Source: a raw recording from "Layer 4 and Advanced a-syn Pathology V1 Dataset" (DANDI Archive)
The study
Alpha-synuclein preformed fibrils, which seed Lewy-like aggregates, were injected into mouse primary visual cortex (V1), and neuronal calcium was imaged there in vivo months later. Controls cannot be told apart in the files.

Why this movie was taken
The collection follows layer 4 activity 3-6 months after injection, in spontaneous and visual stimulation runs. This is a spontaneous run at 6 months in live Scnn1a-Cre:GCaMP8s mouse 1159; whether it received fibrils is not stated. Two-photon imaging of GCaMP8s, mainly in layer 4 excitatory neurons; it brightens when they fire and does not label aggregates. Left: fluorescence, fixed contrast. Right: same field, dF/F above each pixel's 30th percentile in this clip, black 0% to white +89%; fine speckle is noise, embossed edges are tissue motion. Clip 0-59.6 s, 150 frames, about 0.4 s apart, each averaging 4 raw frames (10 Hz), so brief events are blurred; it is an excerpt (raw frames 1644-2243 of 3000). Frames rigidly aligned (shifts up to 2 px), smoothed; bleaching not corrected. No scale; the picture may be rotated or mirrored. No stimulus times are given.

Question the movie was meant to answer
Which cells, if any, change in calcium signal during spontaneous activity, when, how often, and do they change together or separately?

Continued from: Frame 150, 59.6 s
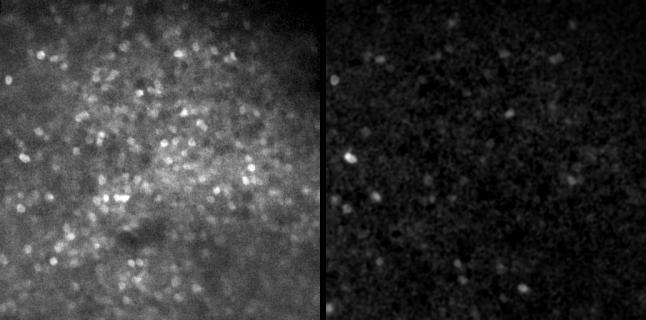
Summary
Layer 4 excitatory neurons are known to amplify thalamic input through recurrent excitation, restrained by inhibition. Here, with no stimulus, that circuit moved between busier and quieter states, and within each a few somata at a time fired bursts that loaded them with calcium, then handed over to others. Activity broadened from a few cells at 0 s to a partly clustered group lower left of the vessel gap at 4.8-6.4 s, which faded by about 11.6 s. A quiet period followed, with almost no active soma at 16 s and a brief, scattered near-coincidence at 22.8 s. The strong neuron right of the gap fell silent by 17.6 s, fired again from 25.2 s, was strongest around 30 s and tapered until about 40 s. Strong firing then moved to lower-left and far-left cells (35-41 s), a cluster cell above the gap (42.4-47.6 s), cells below the gap, on the left and upper left (46-52 s), and far-left cells again (53-59.6 s). A diffuse signal repeatedly rose and collapsed while individual somata kept their own timing.

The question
Largely answered for strong events. Of 97 sites with a clear event (about 28% dF/F above their surroundings), 60 had one, 26 two and 11 three or more. The strong neuron was active at 0-16 and 25-40 s; a lower-edge cell stayed raised from 32 s to the end; a far-left site was raised in at least five periods (about 9.6-15, 17-21, 38-46, 47.6-52 and from 59 s). Events lasted from about a second to tens of seconds. Cells change separately in detail, but not independently: among 68 responsive sites, on average about 9 were strongly raised (above about 31%) in the first 10 s, 1 from 10 to 30 s, 3-4 from 30 to 40 s, 8 from 40 to 50 s and 6 after that. Up to 16 were raised together at 48.8 s and 14 at 6.0-6.4 s, more than shuffled timing gives (99% of maxima at or below 13). This is partial co-recruitment, not a whole-population burst. The busiest periods also held the most tissue movement, so arousal may set the state, but movement can also create or inflate weak rises. Exact spike rates remain unresolved because averaging blurs brief events. Pathology cannot be assessed.

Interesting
1. One far-left site fired repeatedly, including at 14, 17.6, 39.6, 48 and 59.6 s. It may be unusually excitable or receive recurring input. Confidence is moderate, as touching cells could be merged. Test: extract its trace across the full run and stimulation runs, with single-cell-resolution imaging.

2. Several neurons stay raised for many seconds and then taper, notably the strong neuron from 25 to 40 s, while another cell's flash at 40.4 s loses about 70% of its height in 0.8 s. Prolonged firing is likely; slow clearance in that cell or weakened inhibition is possible. Test: targeted electrical recording with GCaMP imaging, then comparison of known fibril and control mice with post-hoc phospho-synuclein staining.

3. The diffuse surges probably report widespread activity of dendrites and axons, in or out of focus. In the twelve largest steps 93-100% of labelled somata brightened with the tissue around them and contrast did not fall, and some rises were regional: right at 19.2 s, upper field first at 37.2 s, left at 52-56 s. In layer 2/3 of mouse V1, shared fluctuations of such neuropil signal are coherent over at least 200 µm and stronger than between cells [PMC5519560]. Somata that looked dark during surges were mostly resting below their clip baseline. Confidence is fairly good; small depth changes remain possible, especially at 1-4 and 42 s. Test: add a calcium-insensitive label, and record running and pupil size.

